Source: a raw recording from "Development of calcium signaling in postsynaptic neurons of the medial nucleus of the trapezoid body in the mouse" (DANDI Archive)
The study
The medial nucleus of the trapezoid body (MNTB) is an auditory brainstem relay of glycinergic neurons, each driven by a giant glutamatergic synapse, the calyx of Held. The authors image calcium in slices from mice aged one day to three weeks, spanning hearing onset (about day 12), while giving receptor agonists or trains of electrical stimuli.

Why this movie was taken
It is one recording of many, made to compare calcium signalling through different receptors across ages. Here NMDA, agonist of NMDA-type glutamate receptors, is applied to a slice from a male mouse at postnatal day 7. Widefield GCaMP fluorescence (brighter when calcium rises). Left: fluorescence, not bleach-corrected. Right: change from each pixel's level in the first 40 s, roughly bleach-corrected; dark grey is no change, black -10%, white +30%. 100 frames (every second raw frame), 0 to 673.7 s, usually about 6 s apart, with a time jump after frame 12 (apparently about 78 s). Pixels binned 4x4; scale, drug timing and dose not recorded. Motion is uncorrected: paired light and dark edges suggest movement, slowly darkening cells may be bleaching, and bands or uniform shifts may be optical. Not chosen for its content; may be uneventful.

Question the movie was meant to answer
Does calcium change in the MNTB at this age when NMDA is applied, and if so when, where and for how long?

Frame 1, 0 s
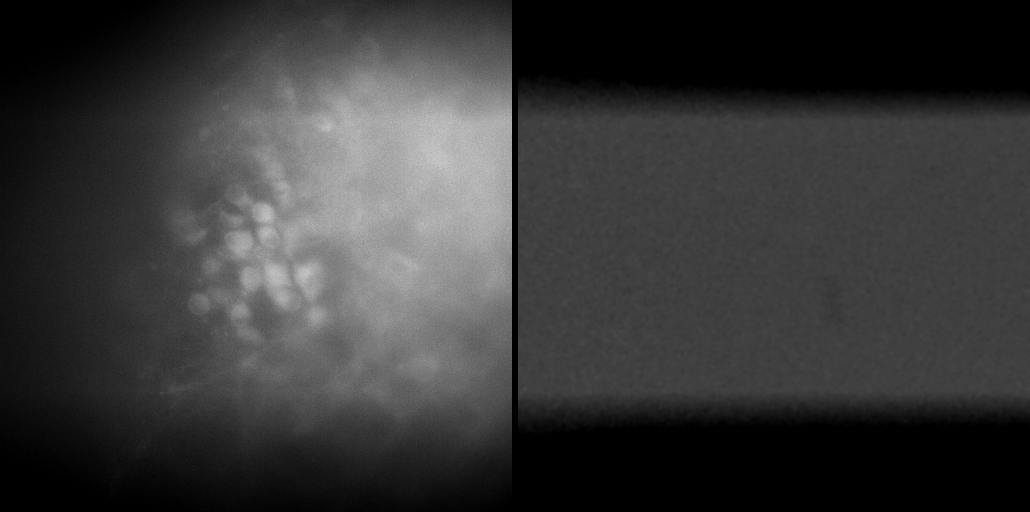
The GCaMP-expressing cells clustered in this slice are most likely MNTB principal neurons: about fifteen to twenty compact, rounded somata packed side by side, as expected for cells that receive most of their drive directly on the cell body. The haze beside them is probably out-of-focus expressing cells and processes deeper in the slice. In the intact brainstem, each neuron is driven by one calyx of Held and sends glycinergic inhibition to other auditory nuclei. Calyceal glutamate opens fast AMPA receptors and slower, calcium-permeable NMDA receptors. At P7, before hearing onset, other work shows large NMDA currents here that later decline. Bath NMDA bypasses the calyx and asks whether these receptors can load the cell with calcium, directly or through depolarization that opens voltage-gated calcium channels; magnesium block at rest could limit the response.

For now no neuron is visibly changing, which does not prove that all are healthy or at low calcium. Several somata glow evenly, with little sign of a darker nucleus. In neonatal cortical slices, such "filled" cells are often calcium-loaded neurons injured by cutting (PMC11232372), although overlap or defocus could look similar. In the lit middle of the field the change map is near zero, apart from one faint dip at a soma on the cluster's edge; the shadowed tissue above and below cannot be read. Nothing yet indicates an NMDA response.

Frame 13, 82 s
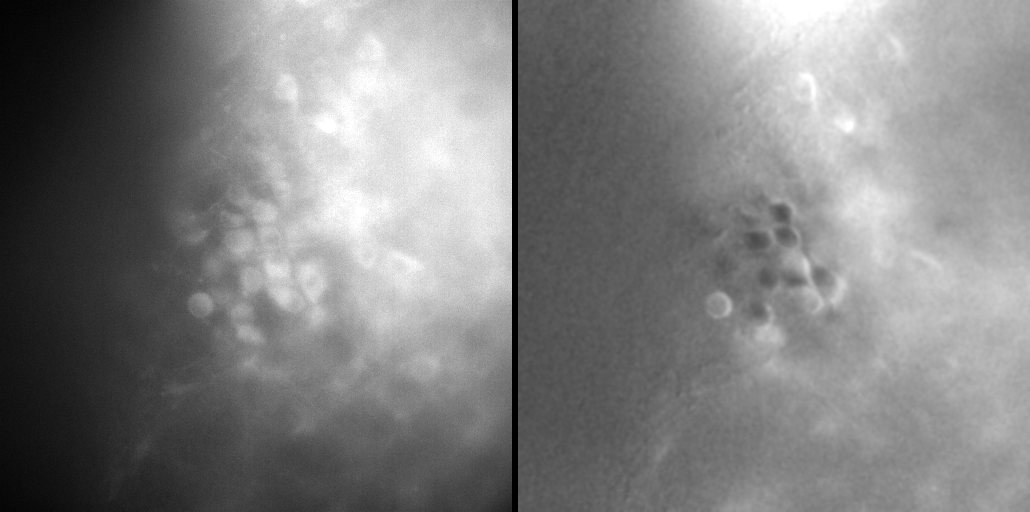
NMDA has probably now reached the slice. Tissue that was flat through 75 s is broadly brighter, most in the haze beside the cluster, about 18 to 25% above its early level. The nearly cell-free side gains only about 4%, so brighter lighting alone is an unlikely cause. This fits many neurons and processes loading with calcium through NMDA receptors and the voltage-gated channels they recruit. About 78 s went unrecorded just before this view, so the onset, rise speed and peak are lost, and without a recorded drug time the link to NMDA is an inference.

The neurons respond unevenly. A well-isolated soma on the cluster's cell-free side brightens by about 12% across its width, strongest at the rim, and two compact cells above the cluster brighten by about 24 to 28%. About ten of the initially bright somata gain less, about 3 to 11%. They look dark only against brighter surroundings; none lies below its starting level. Since out-of-focus light also rose over them, their own signal may already have lost ground through swelling, defocus or indicator loss. The tissue has shifted slightly across the gap as well.

Earlier, a different soma, at the cluster's edge facing the deeper tissue and near the faint initial dip, brightened steadily from about 34 s to about 9% at 75 s while its neighbours stayed nearly flat. That favours a slow calcium rise in this cell, possibly spontaneous, from injury or from early drug arrival.

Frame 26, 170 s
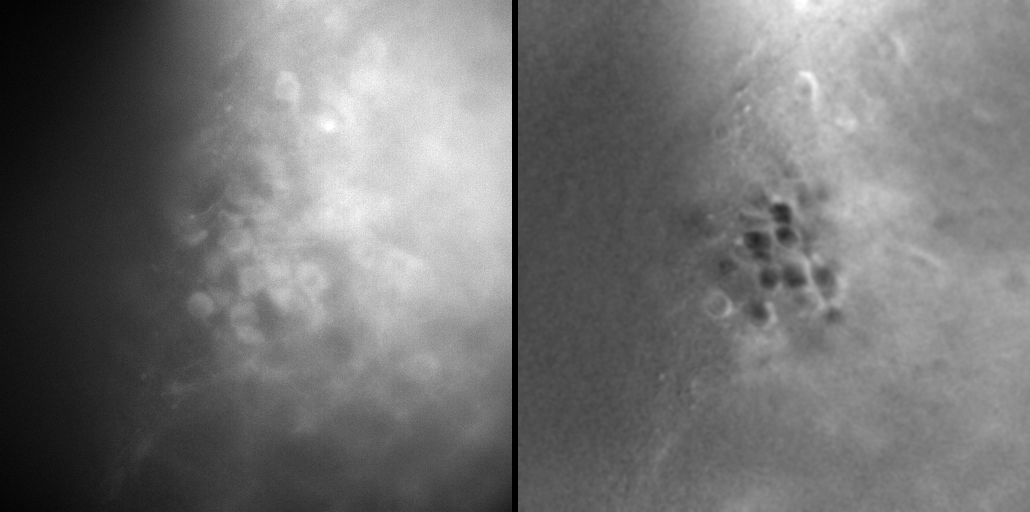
The broad rise is subsiding slowly and incompletely. The deeper tissue has lost only about a quarter of its 82 s elevation and still stands roughly 13 to 19% above its early level. The two compact cells above the cluster also fade but stay clearly bright. NMDA receptors may be desensitizing while agonist persists, or pumps and exchangers may be clearing calcium as it washes out. Bleaching could add to the fall, because the dim tissue beside the cluster darkens too.

The isolated soma on the cluster's cell-free side fades faster in its centre than at its rim, falling from about 12 to 7%. The different cell that rose early, facing the deeper tissue, no longer looks evenly filled: it is now a broad, dim ring around a darker centre.

About ten clustered somata keep losing signal and look steadily darker against their surroundings, although only about four are now slightly below their starting level. Their edges soften while fine processes and beads beside the cluster sharpen, so the tissue has probably shifted in depth, perhaps through NMDA-driven swelling. Swelling with indicator dilution or loss, or this change of focus, seems likelier than calcium falling far below rest. These neurons' calcium therefore cannot be read reliably.

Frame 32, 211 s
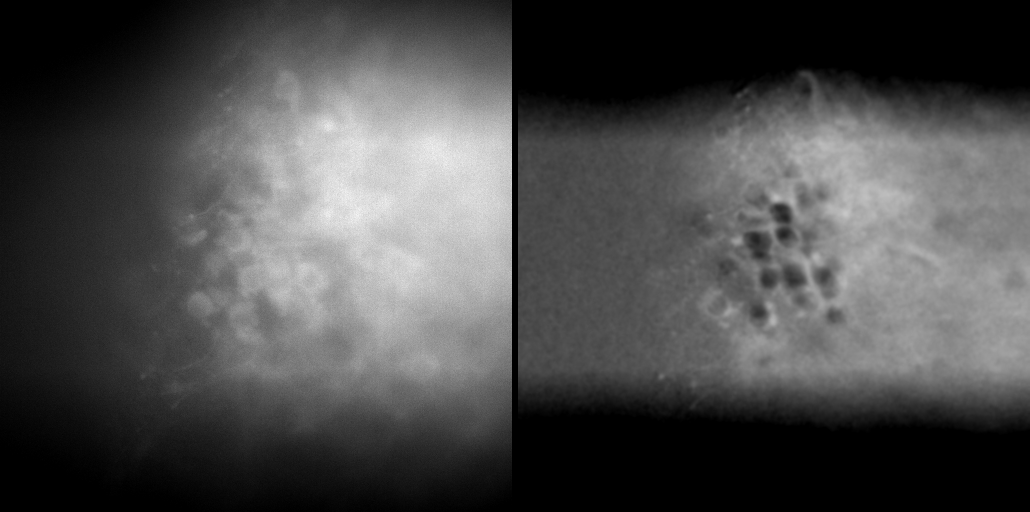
The neurons show no new calcium response, but they have not settled. About ten clustered somata continue to lose signal slowly, and roughly six now lie slightly below their starting level, mostly by less than 3%. The others look dark because the tissue around them remains brighter. Their dark shapes in the change map mark where the cells shone at the start, so fixed outlines there do not show that the cells have stayed still. The somata in the fluorescence view keep blurring and creep slightly sideways, which fits swelling, a focal shift or loss of indicator better than calcium alone.

The isolated soma on the cell-free side now stands out from its surroundings about as much as it did before the broad rise. Its calcium response has therefore probably mostly ended, although movement also affects that contrast.

Beyond the cluster, the tissue still holds about two-thirds to three-quarters of its 82 s elevation. This could be continuing calcium entry through NMDA receptors if agonist remains, or slow clearance, with scattered light from shifted cells adding to it.

The straight-edged dark bands at 184 to 191 s and again at 211 s dim cells and background alike and vanish between, so they are optical and do not represent falling calcium.

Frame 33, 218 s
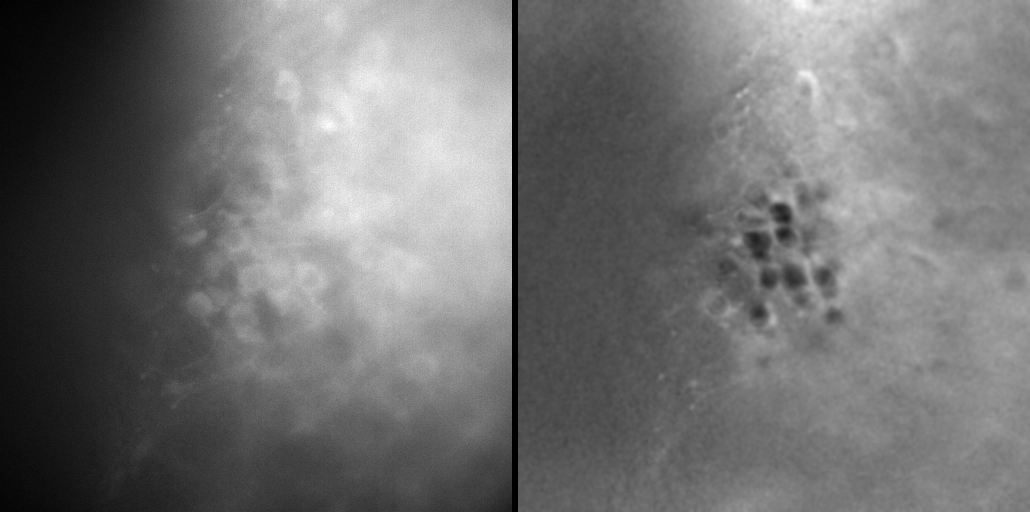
The neurons show no new calcium response in these 6 s. About ten clustered somata stay darker than the tissue around them, at nearly the same depth, although only about six are below their own starting level. The isolated soma on the cell-free side keeps a faint ring. This steadiness through a large change in lighting shows that the signal loss is local to these cells. It is probably swelling, a focal shift or lost indicator, and this step cannot separate them.

With the dark bands gone, a soma above the cluster is seen again with a bright, hooked edge. In the fluorescence view this is a whole cell that has been brighter since 82 s and has moved slightly; the hook largely marks that displacement. A smaller compact cell beside it also still stands out more than it did at the start, a candidate for lasting calcium elevation.

The tissue beyond the cluster keeps its elevation of roughly 12 to 18%, almost unchanged in this step. The brightening toward the upper edge has been present since 82 s and is far larger over expressing tissue than over the cell-free side, so it may partly belong to the same response, although shading there makes its size uncertain.

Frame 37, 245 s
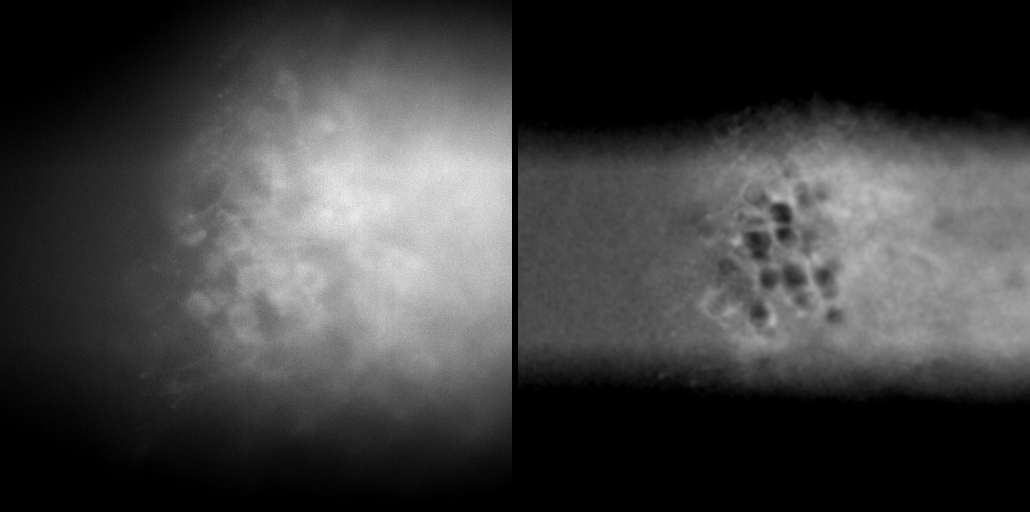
The neurons show no new calcium rise and no recovery over another 27 s. From 218 to 238 s about ten clustered somata remain darker than their surroundings and lose a little more signal. The isolated soma on the cell-free side and the hooked-edge soma above the cluster stay faintly bright. Whatever is affecting these cells, whether swelling, a focal shift or lost indicator, is not reversing, and slight blurring and sideways creep continue. No soma flashes on its own, so there is no sign of repeated calcium transients, although events shorter than the roughly 6 s sampling could be missed.

The deeper tissue also sinks only slightly, by less than 1%, so its elevation is fading slowly rather than ending.

At 245 s broad dark bands cut off the tissue on both sides of the cluster. The strip between them looks lighter beside the blackness, but the tissue and the nearly cell-free background there keep the levels they had in full light. The shadow is optical, and the lit cells can still be read. The hooked-edge soma is now hidden and cannot be judged.

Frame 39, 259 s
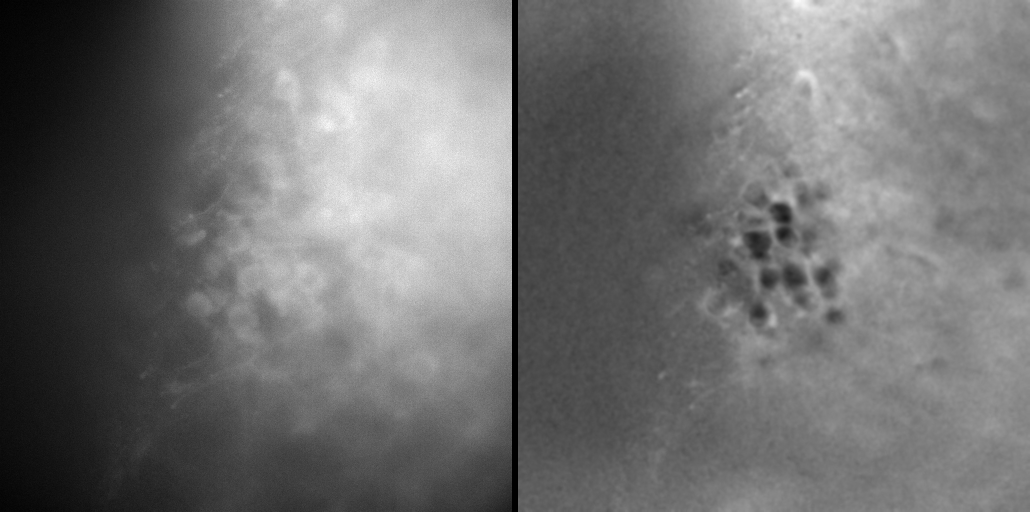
The neurons show no new calcium response and no recovery over these 14 s. About ten clustered somata remain darker than their surroundings, equally in the banded light at 252 s and in the full field at 259 s. Some six of them are slightly below their own starting level; the rest only lag behind the brighter tissue. A loss so indifferent to lighting belongs to the cells, and still fits swelling, a focal shift or lost indicator.

With the shadows gone, the soma above the cluster shows the same hooked edge, so nothing suggests that it fired or recovered while hidden. Beaded processes along the cluster's margin also reappear as light streaks, more likely through displacement or focus than fresh calcium entry.

The tissue beyond the cluster remains about 11 to 17% above its early level, against about 2% on the nearly cell-free side. That difference is too large and steady to come from the moving shadows. It is consistent with calcium staying raised in deeper cells and processes, although light scattered from shifted or swollen cells could contribute.

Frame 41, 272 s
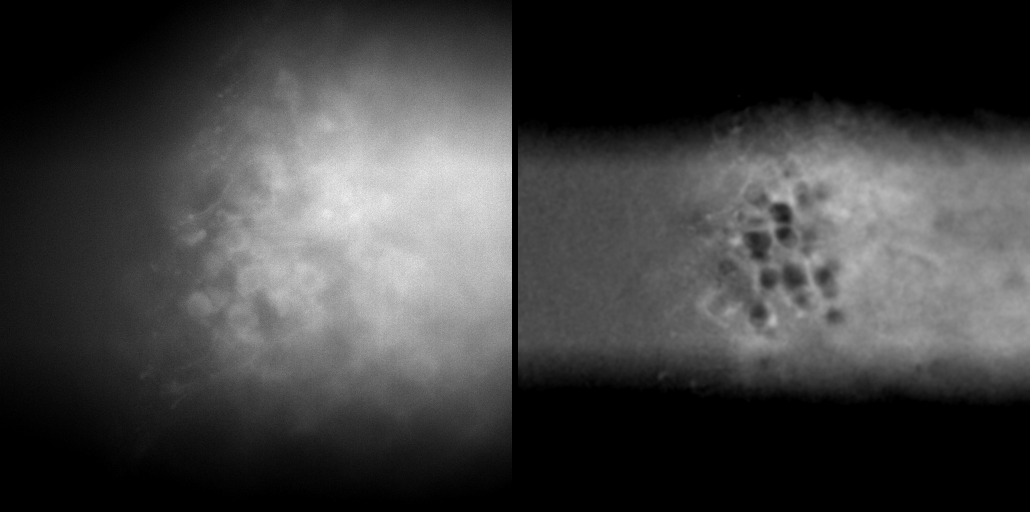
The neurons show no new calcium response and no recovery in these 13 s. From 259 to 265 s, under matching light, about ten somata keep the same darkness against their surroundings, and the isolated soma on the cell-free side and the hooked-edge soma stay faintly bright. The cell-to-cell differences also persist, with strongly darkened somata lying directly beside paler ones, so any swelling, focal shift or indicator loss remains uneven from cell to cell.

Beyond the cluster, a thin curved structure, probably a process or fibre, shows as a light line paired with a dark one. This suggests displacement of the tissue since the start rather than calcium entering the process.

At 272 s dark bands hide the hooked-edge soma. The strip between them only looks lighter by contrast: its tissue and nearly cell-free background keep their earlier levels. There is therefore no renewed NMDA-driven calcium entry, and also no loss of the elevation that the deeper tissue already had.

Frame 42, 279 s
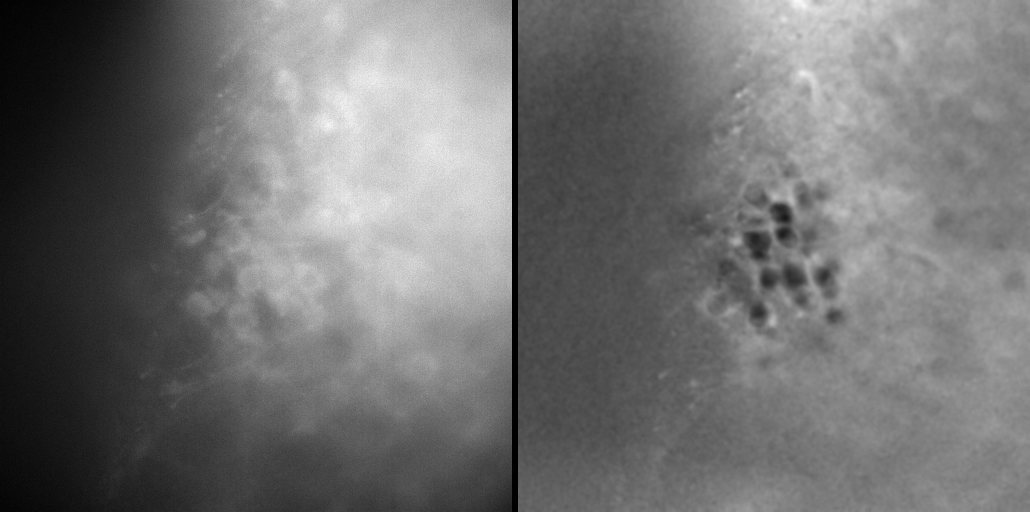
The neurons show no new calcium response and no recovery over these 7 s. About ten clustered somata stay darker than their surroundings, as in the banded light at 272 s. Several have lost signal unevenly: one of a stacked pair and a soma at the cluster's lower end are each darkest on one side, with a paler crescent opposite. Even dilution of indicator by swelling would not by itself produce this. The somata have crept sideways from where they began, so the crescents partly mark displacement, although an off-centre nucleus or overlapping cells could add to them.

With the shadows gone, the soma above the cluster again shows its bright hook, unchanged from before it was hidden, so nothing suggests it responded meanwhile. The smaller compact cell beside it still stands out a little more than at the start, but less than a minute ago, so whatever raised its signal is fading.

The deeper tissue keeps the level it had at 272 s, about 11 to 17% above its start. Uncovering it changed nothing, so its remaining elevation is not produced by the shadow and may include calcium that is being cleared slowly.

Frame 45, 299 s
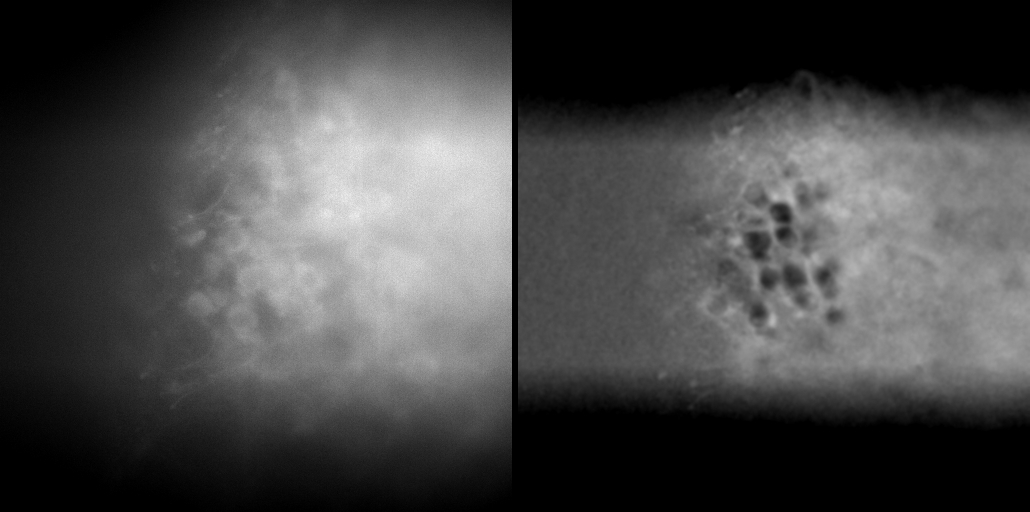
The neurons show no new calcium response and no recovery over these 20 s. About ten clustered somata keep their uneven shading and nearly the same darkness against their surroundings, first in even light at 279 to 286 s and then as shadow closes in on both sides of the cluster by 299 s. The steadiness is only apparent over so short a time: these somata have been dimming by about half a percent per minute relative to their start. GCaMP usually follows calcium within seconds, so such a slow, one-way slide is more likely a gradual change in cell volume, focal position or indicator content than repeated calcium signalling.

The soma above the cluster keeps its bright hook through 293 s. By 299 s it lies in the shadow, where its rim still outlines a darker centre, so its dimming is optical, not calcium clearance. Within the lit strip, neither the tissue beyond the cluster nor the nearly cell-free side changes. The deeper tissue therefore keeps its elevation, with no renewed NMDA-driven entry.

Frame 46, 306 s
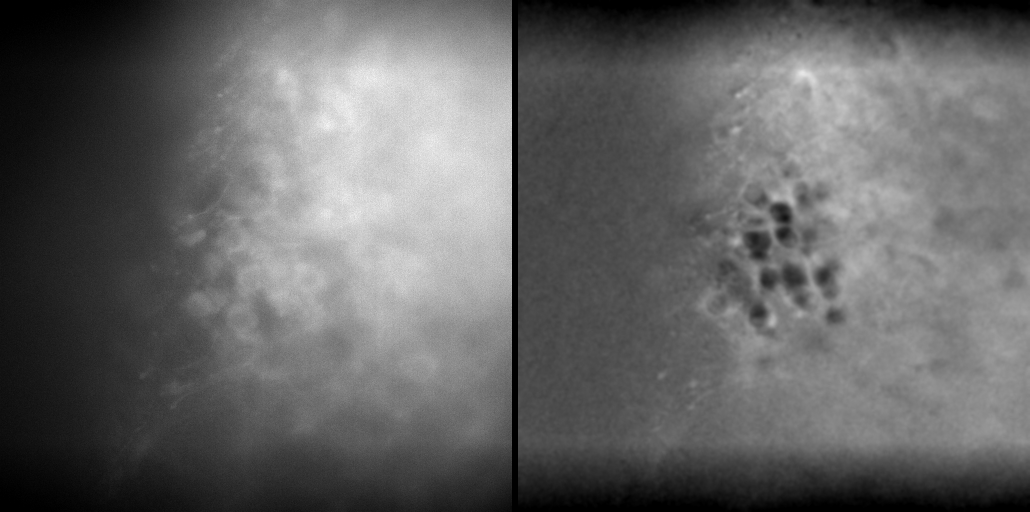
The neurons show no new calcium response and no recovery over these 7 s. As the shadow retreats toward the field's edges, about ten clustered somata keep their lopsided shading and stay darker than their surroundings, so this local loss does not depend on the lighting. In the raw fluorescence, several somata in and near the cluster now appear as broad, dim rings around darker centres, probably cytoplasmic GCaMP around the nucleus. These cells have therefore not emptied of indicator. Some rings look wider than the compact, filled somata that first lay there, which fits swelling, although blur or a different focal plane could also do this.

The soma above the cluster regains its bright hook on leaving the shadow. The hook looks as it did before, so this is a return to view rather than a calcium rise. The tissue beyond the cluster holds its level, so this step gives no evidence of calcium being either cleared or renewed there.

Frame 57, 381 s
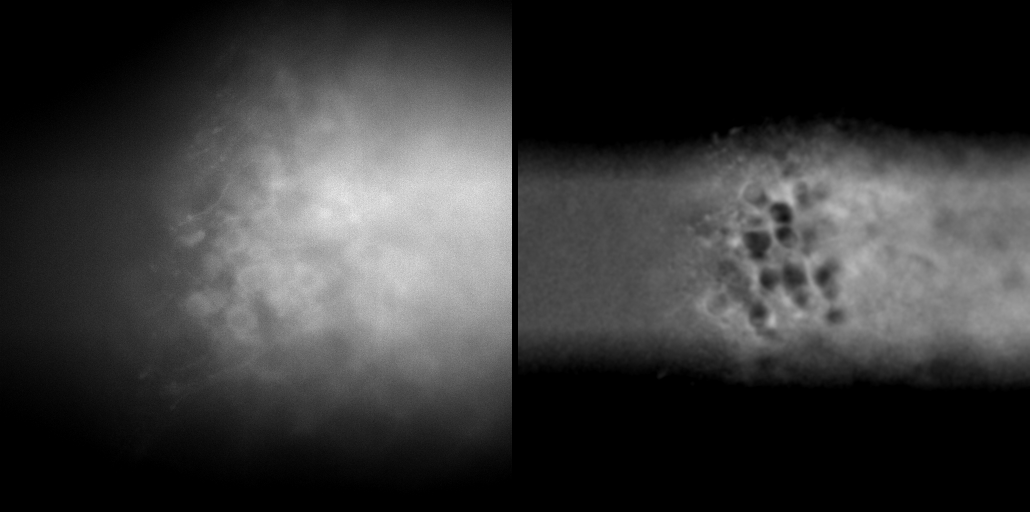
The neurons show no new calcium response and no recovery over these 75 s. About ten clustered somata keep sinking slowly, and by now about seven lie slightly below their starting fluorescence. The loss is therefore progressive rather than fixed. The cluster also moves a little farther sideways and its edges soften further. Together these fit continuing swelling or a creeping change of focus, with or without loss of indicator.

In other neurons, toxic NMDA exposure can cause a delayed, sustained calcium rise. No soma in view shows one here, although cells that have lost indicator or moved out of focus could hide it. Swelling that reverses on washout would probably have begun to recover, but the washout time is unknown.

The small compact cell above the cluster, bright since 82 s, fades until by about 354 s it stands out no more than before the rise. If this tracks calcium, it is one of the longest responses that can be followed in a single cell, although defocus may have helped it fade. The hooked soma near it dims too and disappears into deep shadow at 381 s. In the lit strip neither tissue nor background lightens.

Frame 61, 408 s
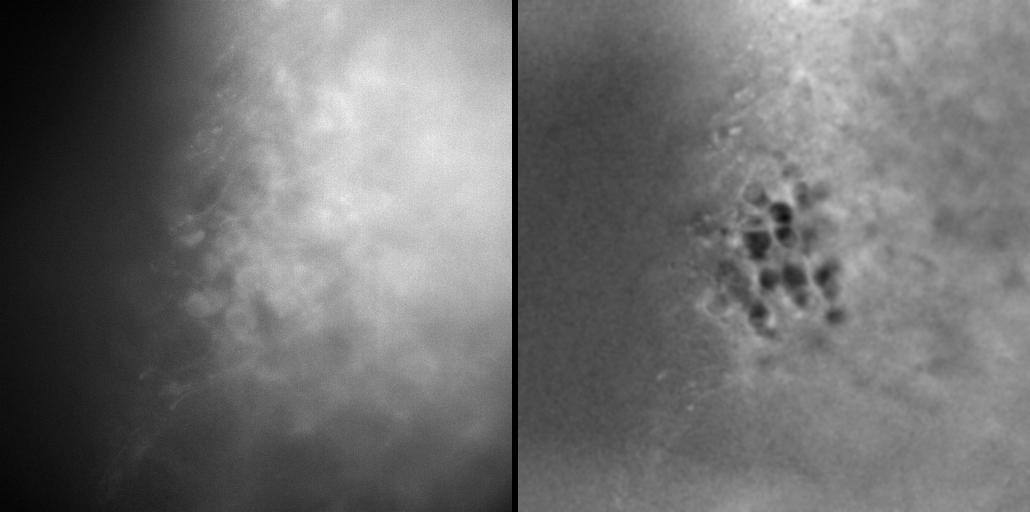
The neurons show no new calcium response and no recovery over these 27 s. About ten clustered somata keep their lopsided shading and their darkness against the surroundings as the shadow retreats in steps and the whole field reappears by 408 s. Over this short stretch nothing changes, but the somata are now blurred and dim in the fluorescence view. That gives no sign that the cells are restoring whatever they lost, whether volume, focal position or indicator.

The soma above the cluster comes back into view as a darker centre with a light edge, its former bright hook nearly gone. Its calcium signal may have decayed, or the cell may have moved or left focus. The beaded processes along the cluster's margin reappear, still sharp.

The deeper tissue keeps its level as the shadow clears, still about 9 to 15% above its start and well above the nearly cell-free side. The moving shadows therefore do not create this elevation. It may be residual NMDA-driven calcium, but scattered light from displaced cells and imperfect bleaching correction cannot be excluded.

